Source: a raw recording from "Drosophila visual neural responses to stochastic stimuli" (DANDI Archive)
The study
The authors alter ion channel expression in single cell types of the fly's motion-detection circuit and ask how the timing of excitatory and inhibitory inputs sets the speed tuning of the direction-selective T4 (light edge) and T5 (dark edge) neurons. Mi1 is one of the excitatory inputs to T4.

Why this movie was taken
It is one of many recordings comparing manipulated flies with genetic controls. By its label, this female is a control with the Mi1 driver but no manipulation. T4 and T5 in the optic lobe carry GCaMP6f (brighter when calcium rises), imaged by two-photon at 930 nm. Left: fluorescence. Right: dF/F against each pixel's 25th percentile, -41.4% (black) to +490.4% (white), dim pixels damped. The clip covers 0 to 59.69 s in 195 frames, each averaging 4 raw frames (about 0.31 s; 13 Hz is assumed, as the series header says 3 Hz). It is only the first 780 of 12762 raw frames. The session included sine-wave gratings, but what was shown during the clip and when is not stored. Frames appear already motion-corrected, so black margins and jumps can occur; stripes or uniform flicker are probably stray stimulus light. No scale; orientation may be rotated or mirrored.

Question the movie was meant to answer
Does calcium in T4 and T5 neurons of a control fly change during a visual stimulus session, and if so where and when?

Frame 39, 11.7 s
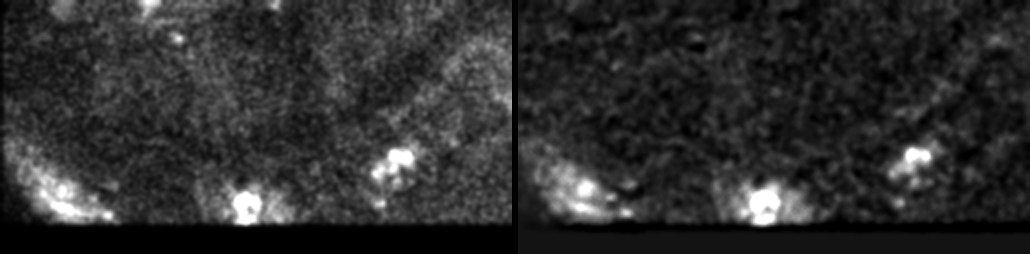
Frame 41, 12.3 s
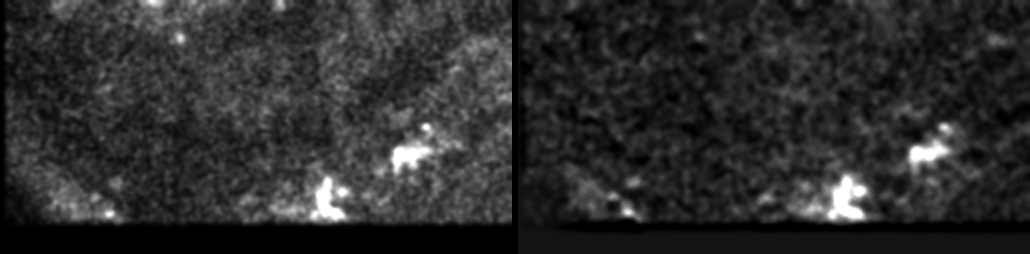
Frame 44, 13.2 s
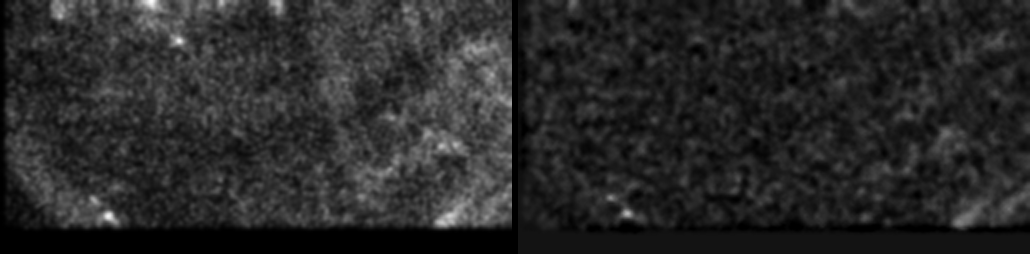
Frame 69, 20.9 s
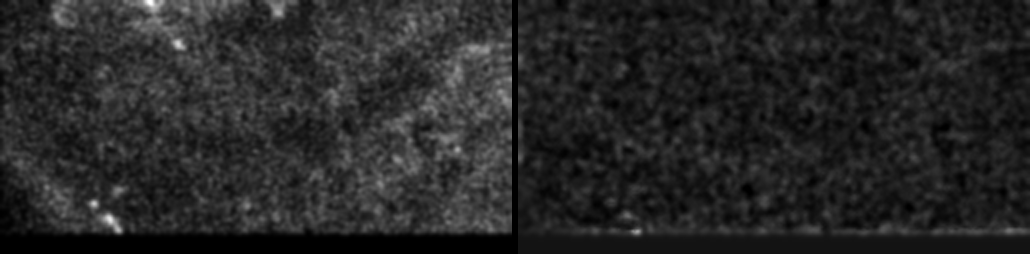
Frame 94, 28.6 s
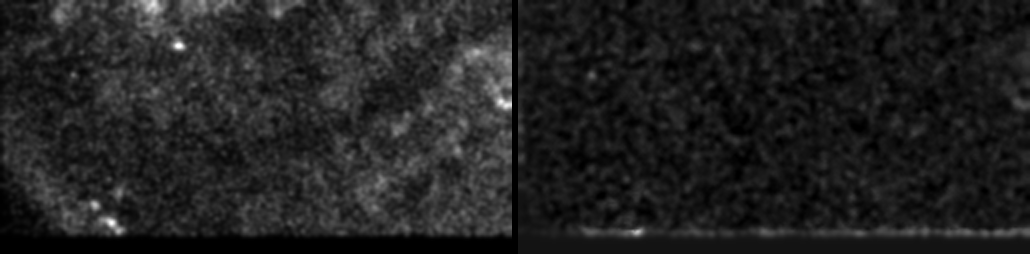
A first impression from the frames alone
Sweep direction reverses between cycles but is the same for the light and dark phase within a cycle. Seen: activity runs from the curved edge toward the dark gap at 10.8-12.6 s and 23.1-24.6 s. It runs the opposite way at 34.5-35.7 s and 46.5-48.3 s, at a similar pace and partly on neighbouring strips. Sideways image shift is below one percent of the width, so tissue displacement cannot make the sweeps. Established: T4 and T5 subtypes with opposite preferences send axons to separate lobula plate layers. Inference: a light edge and then a dark edge cross in one direction, the next cycle reverses it, and different subtypes answer. This would give a direction map without the stimulus file.

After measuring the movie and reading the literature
Fly motion neurons track edges reversing direction
In three of six flies a wave of activity crosses the motion-sensing brain area the same way when the screen brightens and when it darkens, then the opposite way on the next round, as expected if a moving edge crosses the eye and then comes back.

What could not be tested comes first. No stimulus times are stored, the source paper could not be opened, and the clip holds two full cycles of a much longer recording. The moving edge, the layer names and T4/T5 identity are therefore inferred.

T4 and T5 axons map visual space onto the lobula plate, and opposite preferred directions end in neighbouring layers. An edge crossing the eye should send a band of calcium along this map; a returning edge should send it back along the next strip.

The sweeps are real. In the lower strip, activity moves away from the curved edge at 10.5-13.3 and 22.8-26.8 s and back at 34.2-36.4 and 46.2-49.0 s, with r = 0.97, 0.94, -0.97 and -0.88. A sliding window that did not know these times finds the same four, plus one opposite-sign window at 9 s. Sideways image motion is at most 4 px; vertical motion reaches 13 px, but raw and registered data agree. Averaging four raw frames (0.31 s) cannot make sweeps lasting over 1 s, and a fixed baseline per pixel cannot make motion. Excerpting limits the claim to two cycles.

Light identifies the cause. In a fly with stray light but no sweeps, brightness climbs and falls over about 5-6 s, and these ramps contain the main fly's sweeps. Within a cycle the delay between sweeps is 12.2-12.4 s in 3 of 3 analysable flies; between opposite sweeps it changes along x. The main fly is less clean: its L1-D1 delay drifts by 0.32 s per 100 px.

Repetition: the full sequence is in 3 of 6 movies (main and 2 of 5 others), partial in one, absent in one, untestable in one.

The layer claim is narrower. Opposite light sweeps lie 29-44 px apart in 3 of 3 flies, opposite dark sweeps 33-35 px apart in two but only 8-9 px in the main fly. Direction preference for light predicts that for dark in 2 of 3 flies (0.68, 0.74), not in the main fly (0.07; 0.21 when restricted), whose two same-direction strips also differ by 24-31 px. So the reader's direction map is supported by the dataset and only half supported by this movie. A depth shift between cycles is not excluded.

None of this is new biology. Layers and retinotopy are in print, and PMC13211874 opens each T4/T5 recording with light and dark edges in four directions. What remains is practical: stray light and sweep timing recover the stimulus order from files without stimulus records.

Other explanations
1. Sideways tissue displacement. Against: sweeps cover over 200 px, x shift is at most 4 px, and raw and registered data agree. Under 2%.
2. Stray stimulus light. Against: rec_15982379 has clear ramps and no sweeps; each frame's median was subtracted. Under 2%.
3. Spontaneous travelling wave. Against: same signs and times in 3 of 6 movies, locked to light ramps. Under 1%.
4. Another retinotopic stimulus, e.g. a bar rather than an edge. Against: background stays high between L and D sweeps. About 5%.
5. (Against the layer claim only) Depth shift of the imaging plane between cycles moves a different strip into view. For: the brain moves vertically with the stimulus, and depth cannot be measured from one plane. Against: in the two repeats light and dark of one direction, 12 s apart, share a strip. About 8%.
6. (Against the layer claim only) The same neurons answer both directions. For: in the main fly opposite-direction pairs overlap 1.6-2.6 times chance, similar to same-direction pairs (1.8-2.9). Against: in the two repeats same-direction pairs overlap 2.0-2.9 times chance and opposite pairs 0.9-1.3. About 10%.

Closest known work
Nearest: PMC13211874 (opened). T4/T5 recordings always start with ON and OFF edges in four directions; pixels are sorted by contrast and direction preference, then clustered by position and response timing. Same logic; differs in setup and in having stimulus times.
PMC8769539 (opened passages): ON/OFF edges in eight directions, retinotopic T4/T5 terminals, four layers, A and B opposite. Same organisation in finer detail.
PMC5047565 (opened passages): cardinal directions activate separate lobula plate sublayers. Gratings, not edges.
PMC10522332 (opened passages): T4- and T5-dominant regions told apart by light versus dark edges; no sweep map in the passages read.
Maisak et al. 2013 (not opened; title seen in a check's reference list).
What is left as new: only recovering the order of stimulus directions from stray light and sweep timing in files without stimulus records.

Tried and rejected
- Main-fly pixel overlap does not separate same from opposite directions (Jaccard 0.11-0.29; 0.07-0.20). Negative amplitude correlations in the union of masks are a selection effect.
- Main-fly direction index, three inclusion rules, registered and raw: rho 0.02-0.21, none significant.
- Whole-field pooling lowers main r (L1 0.66, L2 -0.78) because the upper lobe and left edge keep their own schedule.
- Sliding windows give extra hits: main 9.0 s; rec_15982595 27.5 s (10 blocks); rec_15982161 several at 15.5-31.9 s and 47.5 s outside the four main sweeps (11-25 blocks). Most are small groups, not excluded as real.
- Main-movie ramp times are contaminated by calcium.
- Could not be run: alternation over all 12762 raw frames; pairing with stimulus times; depth motion; rec_15982697.

